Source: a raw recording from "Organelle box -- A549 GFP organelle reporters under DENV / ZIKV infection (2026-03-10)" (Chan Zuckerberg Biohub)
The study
Live A549 human lung adenocarcinoma cells, each well carrying one GFP-tagged organelle marker, were imaged in 3D every 6 hours on a spinning-disk confocal, in two uninfected wells and in wells given Dengue or Zika virus. The collection lets one marker be compared across these conditions.

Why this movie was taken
It is one field of uninfected control well B5, one of 29 uninfected fields with this marker; nobody chose it for what it shows. Left panel: GFP-tagged G3BP1, listed as a stress granule marker, as a maximum projection that may not span the whole cell depth (gamma 0.7; the brightest parts can saturate). Right panel: label-free phase of the same field, one plane, reconstructed from brightfield. 0.353 µm per pixel. Only 4 frames, at 0, 6, 12 and 18 h after the first; cells can move, divide or detach unseen between them. No correction for bleaching, drift or focus was added. Contrast is fixed across the movies with this marker. Fields of one well may overlap and are not independent replicates.

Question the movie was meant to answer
Without virus, how is the G3BP1 signal distributed in the cells, and do it, cell shape or cell number change over 18 h?

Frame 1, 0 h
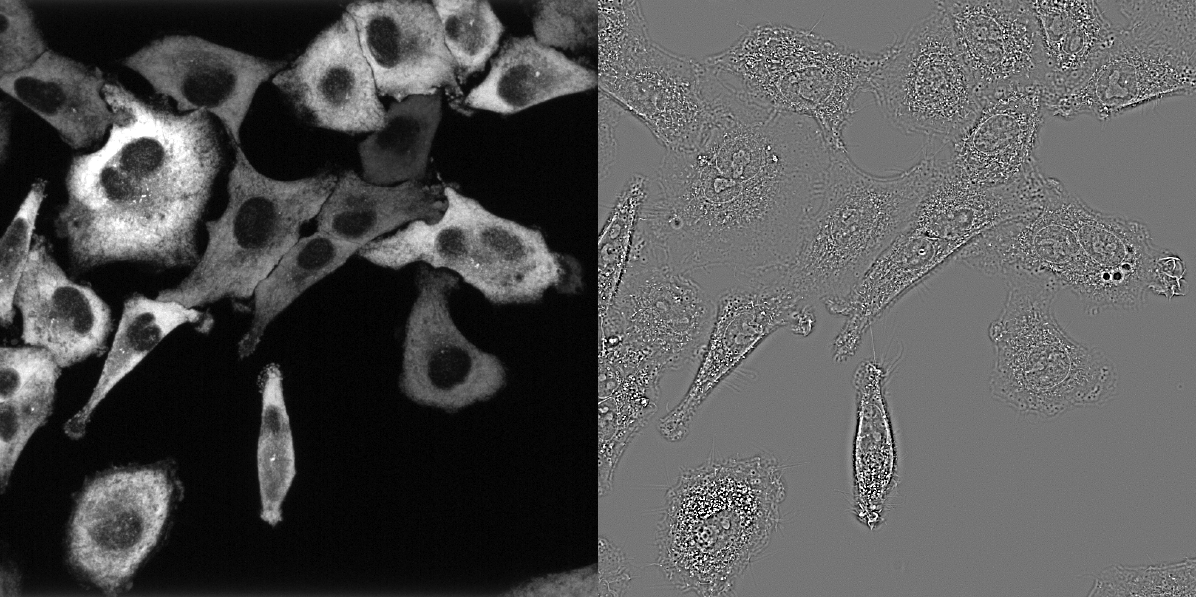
These A549 lung adenocarcinoma cells carry GFP on G3BP1, an RNA-binding protein that drives stress granule assembly. In other work, G3BP1 stays dispersed while ribosomes occupy most mRNA. When stress stalls translation initiation, often through eIF2α phosphorylation, released mRNA binds G3BP1 and the two condense into cytoplasmic granules. Flaviviruses are known to interfere with this response, so these uninfected cells show what the marker does without virus.

At this first time point the cells look largely unstressed. G3BP1 fills the cytoplasm diffusely and is much weaker in the nuclei, which stand out as dark ovals. Several cells hold a few small bright puncta, clustered beside the nuclei in the large, brightest cell. They could be small G3BP1 condensates, but a tight juxtanuclear cluster could equally be tagged protein or autofluorescence in lysosomes; they are too sparse to suggest a widespread granule response. G3BP1 level differs about tenfold between the dimmest and the brightest cell, too much for cell thickness alone and so probably mostly unequal expression.

The culture is subconfluent. Most cells are spread and attached, some touching along narrow borders, while others are spindle-shaped with drawn-out ends and fine fibres in phase, consistent with migration. At least two cells appear to have two nuclei, and no cell is clearly rounded for mitosis.

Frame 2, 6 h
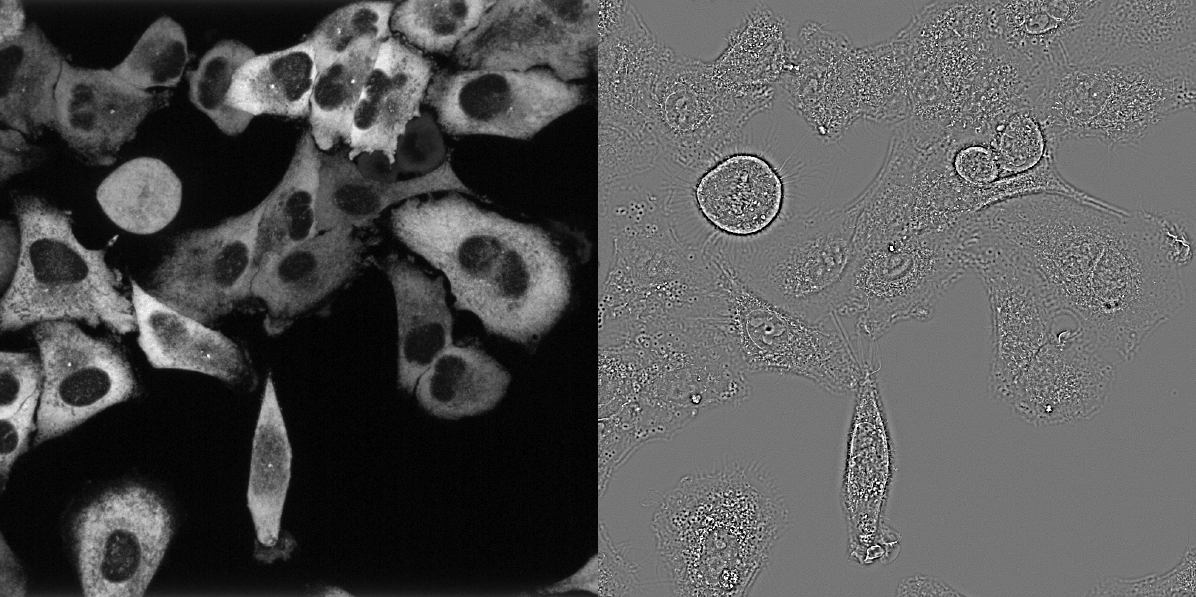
The culture is growing and moving without switching on a stress granule response. One cell has rounded up to about 28 µm across, anchored by radiating retraction fibres, and G3BP1 now fills it without a dark nucleus. That fits mitosis: the nuclear envelope has broken down, and the faint darker central patch is probably condensed chromosomes excluding the protein. It lies where the large, brightest binucleate cell had been and may be that cell, as its large size also suggests, but six unseen hours leave this uncertain.

Two adjoining cells now occupy the place of the isolated cell below the right-hand binucleate one, probably its daughters, though a neighbour could have moved in. Below the upper cluster, the single dimmest cell of the first time point has given way to two small, rounded, touching cells that are similarly dim and already have dark nuclei. They are probably its daughters, not yet respread after division; detachment is less likely.

Elsewhere G3BP1 remains diffuse and depleted from nuclei, with only one or two puncta in some cells. The spindle-shaped cell has barely moved, whereas many neighbours have respread or changed position.

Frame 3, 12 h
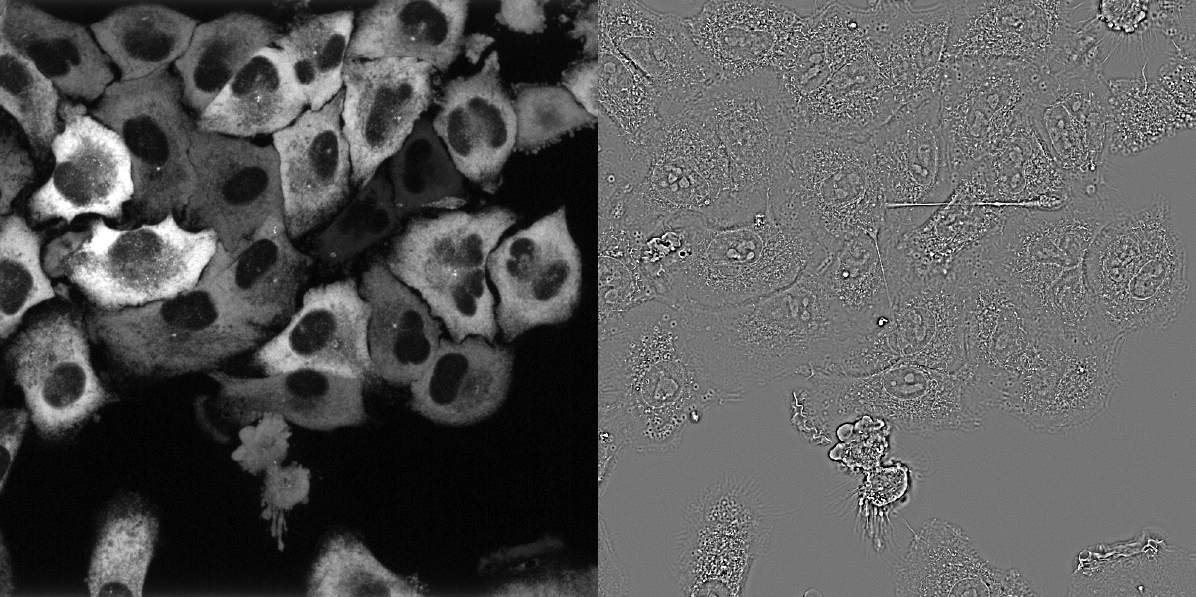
The culture is filling in by spreading, migration and division, still without a widespread stress granule response. The upper cells now form a nearly continuous sheet. The rounded cell is gone, and two very bright neighbours lie nearby; they could be its daughters, since both carry many fine puncta around the nucleus, like the brightest cell at 0 h, but immigration is possible. Elsewhere G3BP1 remains diffuse, with only a few puncta per cell.

Two adjoining cells with lobed or multiple nuclei occupy the site of the right-hand binucleate cell. An abnormal division of that cell could explain them: in other tetraploid cells, extra centrosomes form multipolar spindles, and one daughter often encloses the chromosomes of two or more poles (PMC7250578). The dim rounded pair is replaced by two spread, similarly dim cells, favouring recent division over detachment.

Where the spindle-shaped cell stood are two blebbed bodies of similar size and equal G3BP1 level, joined at a narrow neck and anchored by retraction fibres. Each has a small darker centre but no full nucleus. Late division, with compact chromosomes excluding G3BP1 and a cortex still blebbing, fits this symmetry best, though a dying cell breaking up cannot be excluded. Another rounded, blebbing cell with retraction fibres is cut by the upper edge of the field; division or death is possible there too.

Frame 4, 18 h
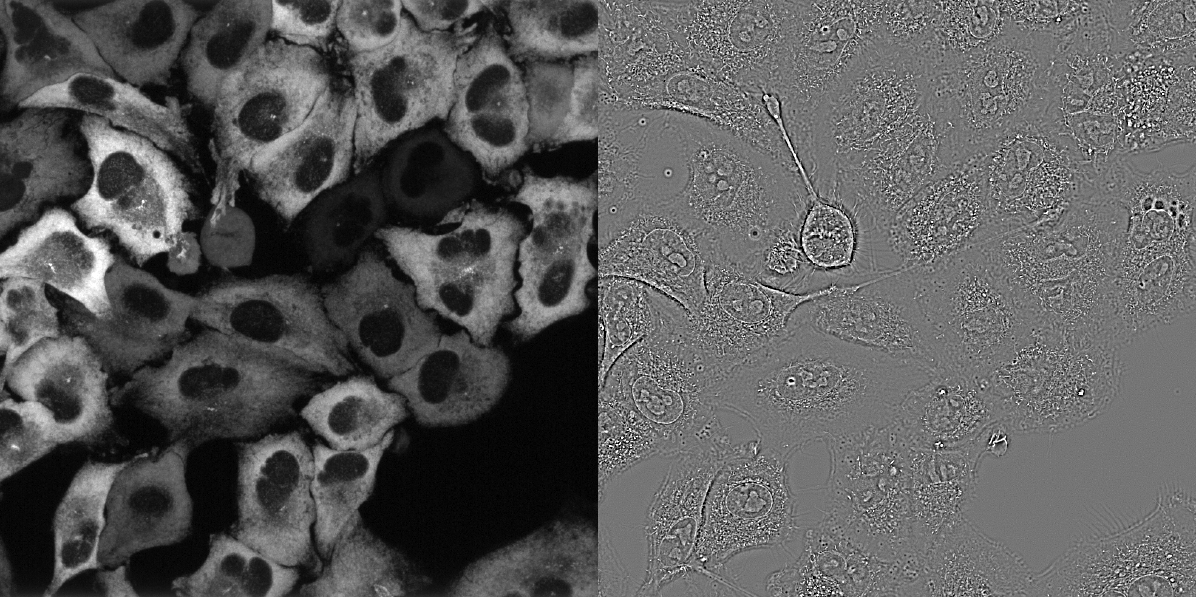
The culture keeps dividing and filling open space, and G3BP1 remains mostly diffuse. A dim cell near the centre has rounded up to about 21 µm across, with a long process in phase that seems to tether it; G3BP1 fills it except for a thin dark bar, matched by a line in phase. This is probably a metaphase plate seen edge-on, its packed chromosomes excluding the protein.

Where the blebbed pair lay, two spread, adjoining cells of similar G3BP1 level now sit. They are probably the pair respread after division, which argues further against death there, and their lobed nuclei could reflect recent nuclear reassembly, although neighbours may have moved in.

Several cells, including the brightest, hold irregular G3BP1 clusters beside the nucleus. In the multinucleate cell on the right the cluster sits between the nuclei. Such tight clusters may be tagged protein in lysosomes or aggregates, which often gather there, more than typical scattered stress granules; the marker alone cannot decide. Puncta are no denser for the area of cell than at the start. A small rounded body beside the mitotic cell also holds bright clumps and may be a dying cell or fragment. Over 18 h, without virus, growth and movement change this field more than G3BP1 distribution does.

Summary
G3BP1 stays dispersed while translation is active. In other work, stalled initiation frees mRNA, which condenses with G3BP1 into stress granules. These uninfected A549 cells kept G3BP1 mostly diffuse in the cytoplasm and depleted from nuclei at all four times, with only a few puncta, mainly beside nuclei.

Growth and movement dominated. At 0 h the culture was sparse and spread, with some binucleate cells. At 6 h one large cell had rounded up, probably in mitosis, with G3BP1 filling it, and a dim rounded pair stood where a single dim cell had been, probably its daughters. By 12 h the upper cells had nearly closed into a sheet. Two bright cells near the former rounded cell could be its daughters, and a joined, blebbed pair, probably in late division, had replaced the spindle-shaped cell. At 18 h two spread cells occupied that site, which supports division over death. Another cell was probably in metaphase. A small rounded body with bright clumps may be dying.

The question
The movie answers much of it for this field. All four frames clearly show G3BP1 diffuse in the cytoplasm and low in interphase nuclei, with about tenfold differences between cells and no widespread granule response. Puncta did not become denser: the strongest ones went from about 1.1 to 0.6 per 1000 µm² of cell, while the same count in a Zika-treated field rose from about 1.0 to 5.5, so an overt granule response would have been noticed. Juxtanuclear clusters are present at 0 h and conspicuous in several cells at 18 h. The typical G3BP1 signal fell by about a fifth, as it did in two other uninfected fields; bleaching, dilution by growth and a changing mix of cells cannot be separated. Cell shape changes through spreading, migration and mitotic rounding. Cells in the field, counting those cut by its edge, rise from about 24 to about 40, and the covered area from about 43% to 69%, but division and immigration cannot be separated at 6 h intervals. Granules that form and dissolve between frames would be missed, and one field cannot represent the well.

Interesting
1. Binucleate cells may divide with different outcomes. The brightest one may be the unusually large mitotic cell (about 28 µm across, against 21 µm for the one at 18 h) and may have yielded two cells with single nuclei by 12 h, whereas the right-hand one may have yielded cells with lobed or multiple nuclei. Merged chromosome sets could segregate on bipolar or multipolar spindles, and multipolar divisions of tetraploid cells often give multinucleate daughters (PMC7250578). Confidence is low; imaging every few minutes with histone and centrosome markers would test this.

2. G3BP1 puncta cluster beside nuclei, most clearly in bright cells. They could be lysosomal or aggregated protein, or small condensates. Their presence is fairly certain, their identity is not. LAMP1, poly(A) RNA and eIF3 co-staining, cycloheximide, and untagged cells as an autofluorescence control would separate these. The Zika-treated field shows that tagged G3BP1 can form many bright cytoplasmic puncta; arsenite would show what its typical stress granules look like.

3. G3BP1 level may be inherited. The dimmest cell at 0 h is followed at nearly the same place by a dim pair at 6, 12 and 18 h, always the dimmest cells in the field, suggesting stable clonal expression. Confidence is moderate; frequent lineage tracking, or sorting and regrowing dim and bright cells, would test it.

